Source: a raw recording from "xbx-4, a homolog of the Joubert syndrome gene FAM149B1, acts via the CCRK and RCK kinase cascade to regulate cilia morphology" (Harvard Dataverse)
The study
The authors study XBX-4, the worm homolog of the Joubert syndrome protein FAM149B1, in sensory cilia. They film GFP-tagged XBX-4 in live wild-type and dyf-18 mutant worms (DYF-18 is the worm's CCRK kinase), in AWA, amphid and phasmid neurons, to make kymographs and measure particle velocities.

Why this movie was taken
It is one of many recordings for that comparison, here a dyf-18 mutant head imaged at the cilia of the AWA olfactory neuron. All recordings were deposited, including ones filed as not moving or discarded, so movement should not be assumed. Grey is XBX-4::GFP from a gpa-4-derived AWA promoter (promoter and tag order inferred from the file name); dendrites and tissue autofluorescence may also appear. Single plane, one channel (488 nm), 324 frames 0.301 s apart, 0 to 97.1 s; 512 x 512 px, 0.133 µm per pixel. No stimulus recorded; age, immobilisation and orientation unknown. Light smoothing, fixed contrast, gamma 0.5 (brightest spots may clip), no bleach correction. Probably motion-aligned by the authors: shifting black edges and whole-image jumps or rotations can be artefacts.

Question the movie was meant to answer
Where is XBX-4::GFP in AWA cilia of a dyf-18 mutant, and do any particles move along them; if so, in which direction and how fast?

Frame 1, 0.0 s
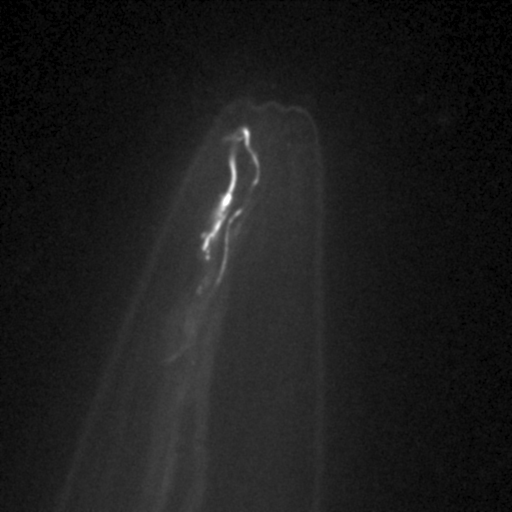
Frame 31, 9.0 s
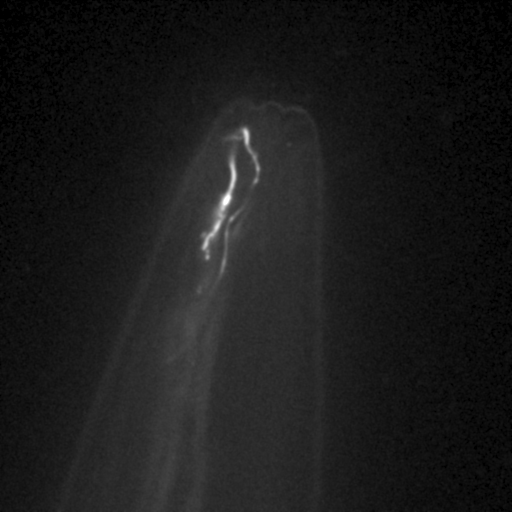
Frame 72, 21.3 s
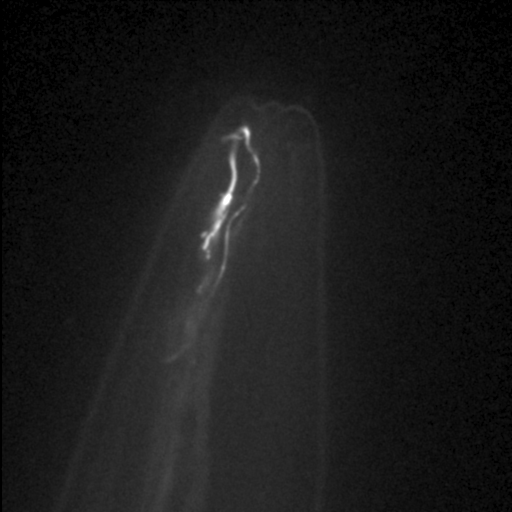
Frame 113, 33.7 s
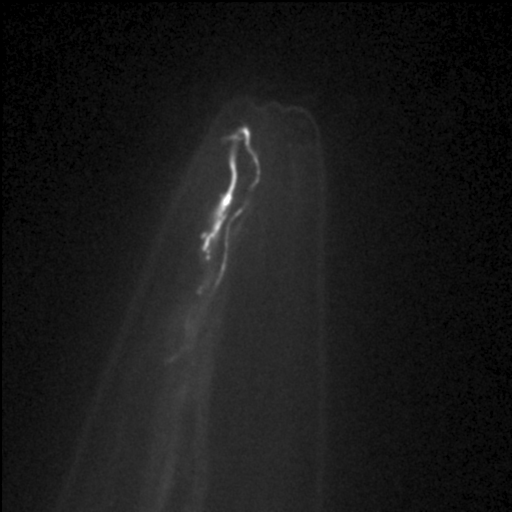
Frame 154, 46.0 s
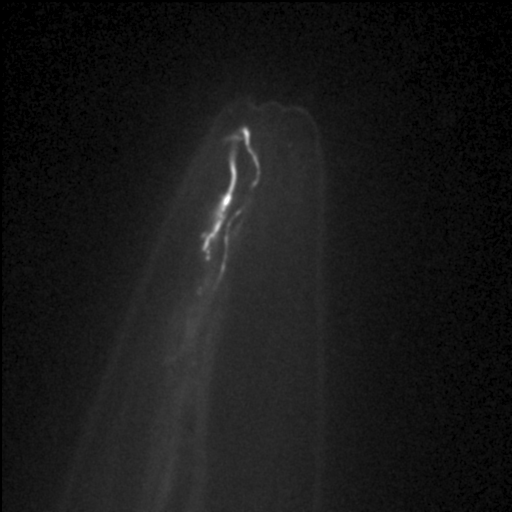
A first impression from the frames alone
XBX-4::GFP trains roughly double their speed along one mutant AWA fibre. Seen: outward spots run at about 0.55-0.7 µm/s in the nose-side part and bridge, then reach about 1.1-1.45 µm/s in the rear segment, with successive trains repeating the pattern. Known: in amphid channel cilia the shift from about 0.7-0.8 to 1.2-1.3 µm/s marks kinesin-II giving way to OSM-3. Inference: a similar middle/distal division may persist in a dyf-18 AWA cilium although CCRK loss alters motor distribution elsewhere. If so, the kinase is not strictly required for the speed change here. The slope of the fibre in depth could produce part of it, because speeds are projected.

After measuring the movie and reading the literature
Cilium cargo speeds up outward in mutant worms
In two of four recordings of worms lacking the cilium-length kinase DYF-18, clusters of a tagged cilium protein more than double their outward speed along one smell-neuron cilium, and in the main recording clusters returning through the acceleration zone keep a steady speed, so viewing angle is an unlikely cause.

What this report cannot test comes first: no motor was imaged, there is no depth stack, a paired same-train speed measurement failed, and the source text was unavailable. The cause is therefore inferred.

Sensory cilia are built by trains carried outward by a slow kinesin (kinesin-II) and a fast one (OSM-3). In C. elegans chemosensory cilia the slow motor leaves part-way and trains accelerate through a 'handover zone' (PMC11043347). Does AWA do this, and does it survive loss of DYF-18/CCRK?

The observation holds in this fibre. Along 26 µm, outward XBX-4::GFP trains form long curved tracks, at 0.60 µm/s (median, n=10) in the nose-side part, 0.80 (n=15) past the bridge and 1.37 (n=16) in the rear. Windowed speed ramps smoothly from about 9 to 19 µm in both halves of the movie, though the second half is slower. It is a 2.3-fold gradual change, not a step. Simulated constant-speed trains stayed flat and simulated ramps were recovered.

Projection has an internal test. Over 10-22 µm outward speed more than doubles while returning trains hold 2.67-2.86 µm/s. Below 9 µm returning trains are poorly resolved (n=3). The fibre is equally sharp in both zones. Slope is thus unlikely as the main cause here. Smoothing and averaging across the fibre do not create a ramp in the simulations.

Counting the main movie, the full ramp is clear in 2 of 4 dyf-18 movies. In 023 speeds are 0.62, 1.22 and 1.62 µm/s; its retrograde tracks also rise, 1.93 to 2.43, so slope may contribute a little there. Movie 028 rises weakly and not monotonically; 022 is unreadable proximally. Of two wild-type movies, one is readable: 049 accelerates from 0.6-0.67 to about 1.1-1.3 by window, but only 0.72 to 1.02 by tracks. So acceleration is not a mutant feature.

A kinesin handover is the best explanation (about 65%, inference). A changed microtubule track or load remains possible (about 24%).

What is new is modest. Acceleration along chemosensory cilia is known. Its presence in AWA, reported to lack clear middle and distal segments (PMC9391949), and its persistence in dyf-18 were not found in papers read. The source quantified velocities and may already contain this. The later, longer mutant ramp is suggestive only: two mutant cilia, one short wild-type cilium, and an uncertain base in the main movie. Imaging KAP-1 and OSM-3 in AWA of both genotypes, with z-stacks, would settle it.

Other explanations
1) Slope in depth (projected speed). Against: over 10-22 µm outward speed rises 2.2-fold while retrograde stays 2.67-2.86 µm/s on the same projected path; a 2.3-fold effect needs a tilt near 64 degrees, about 16 µm of depth over the first 8 µm, but that stretch stays sharp. For: retrograde is weakly resolved below 9 µm, and in 023 retrograde tracks rise about 1.3-fold, so slope may add a minor part there. About 5% as main cause; not tested by a z-stack.
2) Two overlapping fibres joined at the bridge. Against: tracks cross the bridge and the ramp continues about 10 µm beyond it. About 4%.
3) Same motors, different track or load (doublet-to-singlet transition, tubulin modification, membrane drag). Not excluded; about 24%.
4) Gradual run-off of kinesin-II with no defined boundary: compatible, counted within the handover explanation.
5) Alignment or analysis artefact: against it are synthetic controls, time blocks and opposite-direction tracks. About 2%.

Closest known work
Nearest paper opened: PMC11043347, single-molecule IFT in C. elegans chemosensory cilia. Same: outward velocity rises past the transition zone, with a gradual 'handover zone' as kinesin-II leaves and OSM-3 binds. Differs: wild type, kap-1 and mksr-1; motors imaged; not AWA, not dyf-18. Left as new: the slow-to-fast profile in AWA cilia, and its persistence in dyf-18.
PMC11593760 (opened): AWA IFT with OSM-6, proximal stalk only; no distal profile in the passages read.
PMC9391949 (opened): dyf-18 acts upstream of dyf-5 in AWA; loss elongates cilia; AWA lacks clearly demarcated middle and distal segments; no IFT speeds seen. It cites Burghoorn 2007 (dyf-5 affects kinesin-2 docking/undocking and reduces speed) and Yi 2018 (MAK and CCRK regulate kinesin-2 motility); neither could be opened, and either might contain related data.
PMC3555962 (abstract only): both kinesins in the middle segment, OSM-3 alone and faster in the distal segment.
PMC11217292 (opened), PMC13126320 (opened), PMC6624019 (opened): no AWA speed profile in the passages read.

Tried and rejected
A dynamic-programming ridge tracker jumped between neighbouring trains: 10 full-length traces gave rear/front ratios from 0.55 to 4.11 (median 2.05), and its retrograde values were scattered (zone medians 0.54-0.90 µm/s, contradicting the straight fast tracks seen). It failed as a paired same-train test and is not used. Extending the path back through the nose bend gave 0.5-0.67 µm/s on both sides, but continuity was not significant (2.5 to 6.5 µm p=0.53; 6.5 to 11.5 p=0.14). A significant 3.5 to 12.5 µm correlation peaked at 0.6 s lag, far too fast for a train and probably a shared brightness or focus change, so distance from the base is not claimed. 022 proximal path and WT 071 gave no reliable speeds. Fast low-contrast values in WT 049 below 2.5 µm (about 2.2) and an isolated 2.22 at 15 µm in one 023 time block are treated as noise.

